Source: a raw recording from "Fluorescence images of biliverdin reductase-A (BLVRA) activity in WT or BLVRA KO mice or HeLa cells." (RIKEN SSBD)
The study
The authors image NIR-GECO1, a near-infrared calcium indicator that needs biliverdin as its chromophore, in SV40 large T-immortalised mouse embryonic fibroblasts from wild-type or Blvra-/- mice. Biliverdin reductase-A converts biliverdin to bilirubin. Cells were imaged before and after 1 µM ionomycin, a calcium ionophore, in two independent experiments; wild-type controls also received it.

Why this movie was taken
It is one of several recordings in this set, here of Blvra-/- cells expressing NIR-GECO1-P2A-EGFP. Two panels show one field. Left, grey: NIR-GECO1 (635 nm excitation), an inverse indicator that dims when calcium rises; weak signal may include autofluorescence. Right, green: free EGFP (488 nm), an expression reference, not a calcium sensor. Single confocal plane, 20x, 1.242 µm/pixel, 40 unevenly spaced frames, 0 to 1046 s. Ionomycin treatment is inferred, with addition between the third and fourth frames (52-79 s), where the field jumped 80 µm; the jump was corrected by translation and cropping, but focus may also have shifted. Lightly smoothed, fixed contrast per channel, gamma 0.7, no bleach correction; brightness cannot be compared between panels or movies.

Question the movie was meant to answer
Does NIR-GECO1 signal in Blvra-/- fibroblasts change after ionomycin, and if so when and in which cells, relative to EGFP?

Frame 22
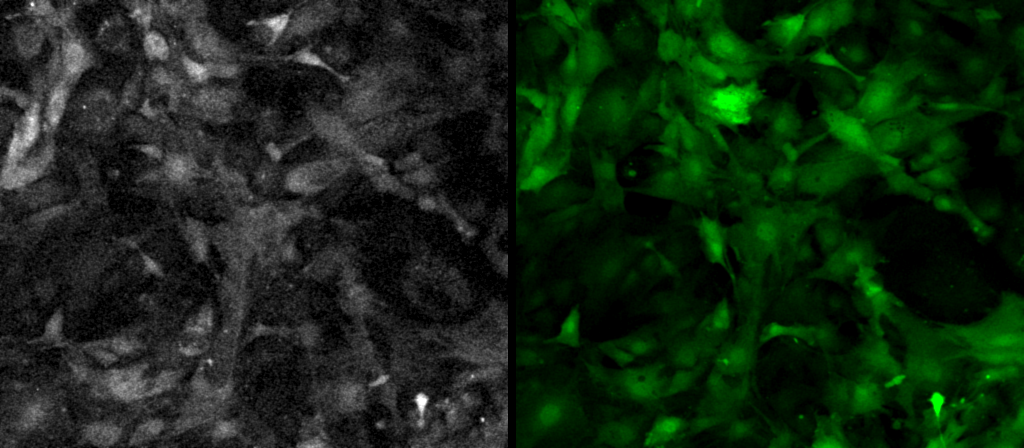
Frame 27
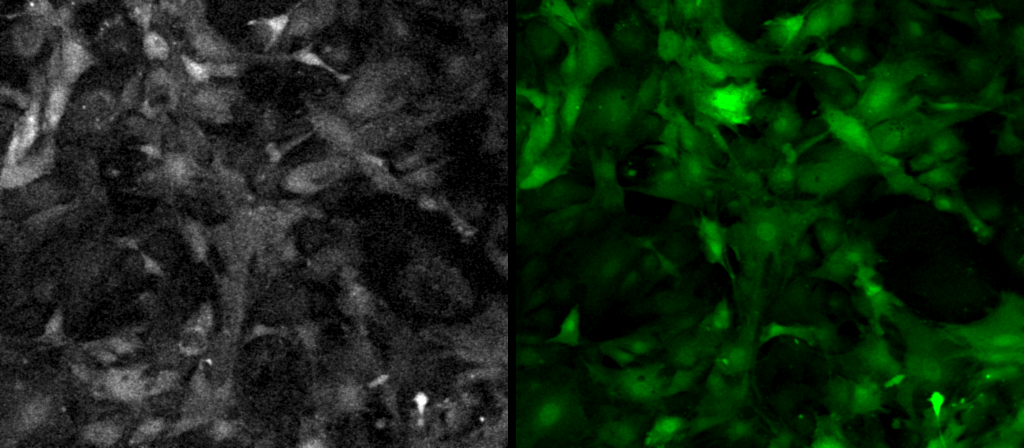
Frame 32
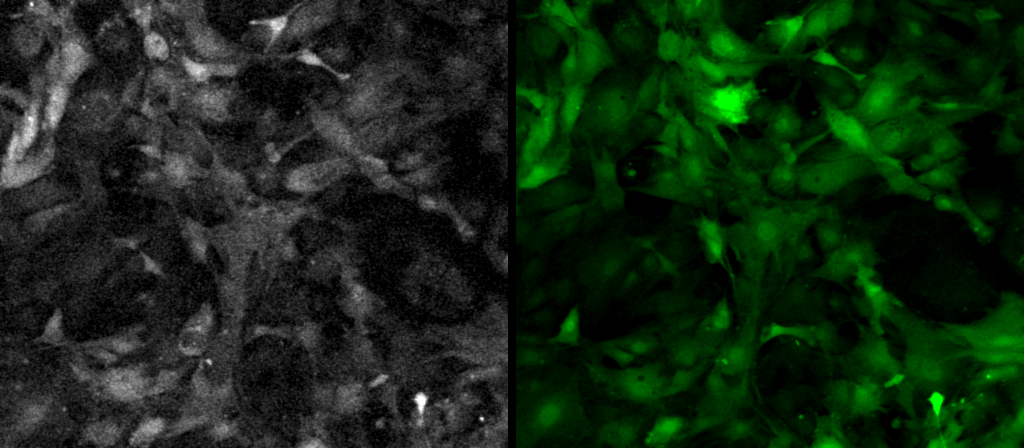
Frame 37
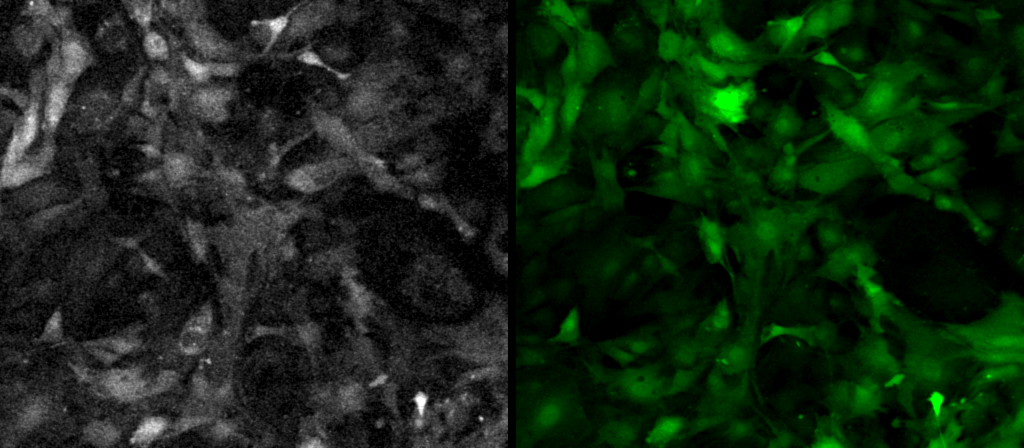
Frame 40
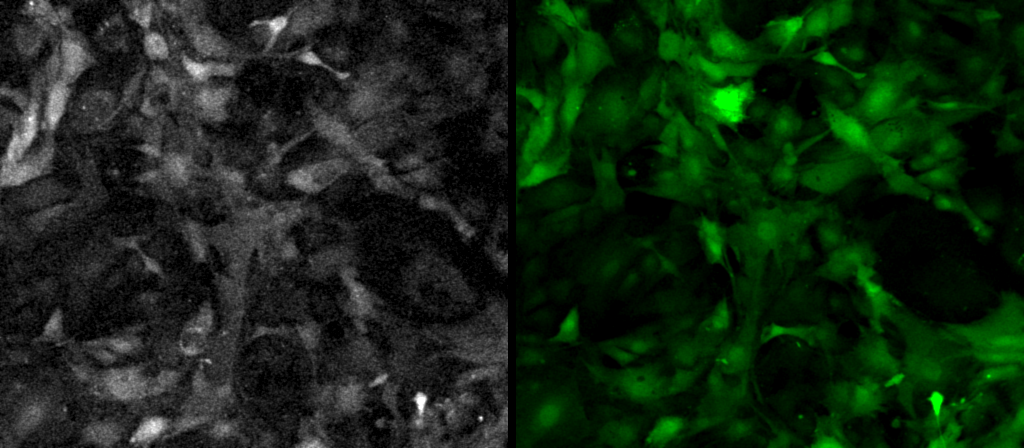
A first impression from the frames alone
One cell recovers NIR-GECO1 abruptly, about ten minutes after the layer dimmed. Seen: this cell stays near a quarter of its starting NIR-GECO1 signal for about ten minutes, then climbs to about 80% by the end, and most of the climb takes about four minutes. EGFP stays constant and neighbours hold their plateau. Known: ionophore leak and pump extrusion act against each other. Inference: the balance may tip suddenly, for example through delayed pump activation, closure of store-operated entry or loss of ionophore from that cell. Apo-sensor reloading with abundant biliverdin is another possibility. A long, flat, dim state is therefore not always a destroyed or bleached sensor.

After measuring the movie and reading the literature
One cell brightens again, ten minutes after ionophore
After a calcium ionophore dimmed the calcium reporter across a layer of mouse fibroblasts, one deeply dimmed cell stayed dark for about eight minutes and then regained about three quarters of its starting signal, while a reference protein in the same cell changed little and most neighbours stayed flat.

What cannot be tested comes first: no second dye, calcium-free medium, inhibitor or in-cell calibration exists here, and wild-type cells lose too much EGFP to compare (1 of 32 and 3 of 55 peaks stable). Cause and mechanism are therefore inferred.

Ionomycin carries calcium into cells, and NIR-GECO1 dims when calcium rises. The layer dimmed within one frame (median NIR-GECO1/EGFP 0.38) and then crept up to about 0.5. One compact fibroblast at the lower edge fell to 0.22, stayed at 0.22-0.26 until about 530 s, drifted up, then climbed to 0.74; half the rise was reached at 830 s. EGFP, area and position barely changed, and the signal returned with the same pattern inside the cell. Focus, thickening and an incoming cell are poor explanations. Smoothing, gamma, cropping and the corrected jump do not produce it: local background, eroded masks and uninverted display values all show it, and the jump was ten minutes earlier. A single plane leaves out-of-plane change possible, but EGFP would share it.

Counts: 1 of 34 deeply dimmed peaks in this field passes 0.7. The other knockout fields give 1 of 14 and 1 of 26, so 3 of 74. These replicates are imperfect. The KO1 cell retracts, its EGFP rises 29%, and its recovery is slower and earlier. The KO2 object is a small body that steps up at about 400 s and fails a stricter dimness test. Eleven of 74 gain more than 0.25, and a spot beside the index cell also rose late. The index cell is the extreme of a spread, not a separate class, and nothing shows dependence on Blvra.

The best reading is a real late fall in calcium. A sensor near saturation turns a smooth fall into a plateau followed by a rise. With an assumed binding curve, the index cell favours a late increase in clearance, weakly if starting calcium was extreme. KO2 does not favour it, and KO1's better fits slow down instead. The first reader's 'sudden tipping' is not demonstrated. Chromophore refilling is less likely but not excluded. That a long dim state need not mean a destroyed sensor is supported in this cell.

PMC10511041, the source, reports only the drop at 1 min. The nearest opened paper, PMC11234650, shows pump-driven, variable calcium recovery over minutes in thapsigargin-treated HEK cells. What is left as new is one ionomycin-treated fibroblast recovering after about eight dim minutes: a new case of a known kind.

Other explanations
1) Smooth calcium decline seen through sensor compression, no switch (about 35%; a sub-case of the best explanation). For: fits KO2 and nearly KO1; continuum of partial recoveries. Against: in the index cell it needs extreme starting calcium.
2) Refilling of sensor with abundant biliverdin, or new protein (about 10%). Not testable here. For: knockout cells have high biliverdin. Against: dimming completes within one 27 s frame and most deep-dimmed cells stay dim; the paper infers sufficient endogenous biliverdin for iRFP670.
3) Focus, thickening or retraction (about 5% for index). Against: EGFP total is about flat, area falls <3%. For: it adds to raw brightness in the KO1 cell (EGFP +29%).
4) Dying-cell autofluorescence or bleed-through (about 5%). For: WT2 bodies rise above baseline while losing EGFP, and the index cell's tail becomes lobed. Against: the index keeps EGFP, pattern correlation is 0.99, and it stops below its starting value.
5) Another cell moving in (<2%): outline unchanged.
6) Photobleaching of neighbours (<2%): field median does not fall.
7) pH effect on a fluorophore (about 3%): not testable.

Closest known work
Nearest: PMC11234650 (opened): HEK cells with thapsigargin. Bulk calcium returns to rest over minutes in about 70% of cells and falls only about 75% in 10-15 min in the rest, despite active CRAC channels, because of PMCA; it also cites PMCA modulation over tens of seconds in T cells. Same: minutes-scale, cell-to-cell variable recovery under a persistent stimulus. Differs: stimulus, cell type, sensor, and a gradual decline without a long dim phase. Left as new: one ionomycin-treated fibroblast recovering after about eight minutes of near-maximal dimming.
PMC10511041 (opened): same cells, sensor and dose; only the drop at 1 min.
PMC9913253 (opened): MDA-MB-231 ionomycin, sharp sustained rise over 300 s, plate-averaged; too short and averaged to show this.
PMC7723245 (opened): NIR-GECO1 family; HeLa calibration with ionomycin; no spontaneous late recovery in the passages read.
PMC11006021 (opened, no matching passages; abstract only): PMCA clearance depends on the size of the calcium rise.
PMC6393164 (original NIR-GECO1): could not be opened.

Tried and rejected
Pixel-level late-rise maps gave extra hits at moving edges and debris; not counted without a stable-EGFP track. Half-maximum EGFP area suggested contraction and re-spreading, but a fixed threshold showed near-constant area. KO1 (355,268), ratio to 1.5, looks like tracker drift: end point 13 px away, ratio above baseline. The same threshold count gives 5 of 24 in WT3 and 1 of 38 in WT2, but no stable-EGFP wild-type peak rises by more than 0.3, so these are treated as EGFP loss, e.g. WT3 (20,110) with EGFP at 0.09. The claim that all three knockout objects show accelerating clearance was tested and dropped. Searches for late ionomycin recovery and delayed PMCA activation found no direct precedent; a limited open-access search.

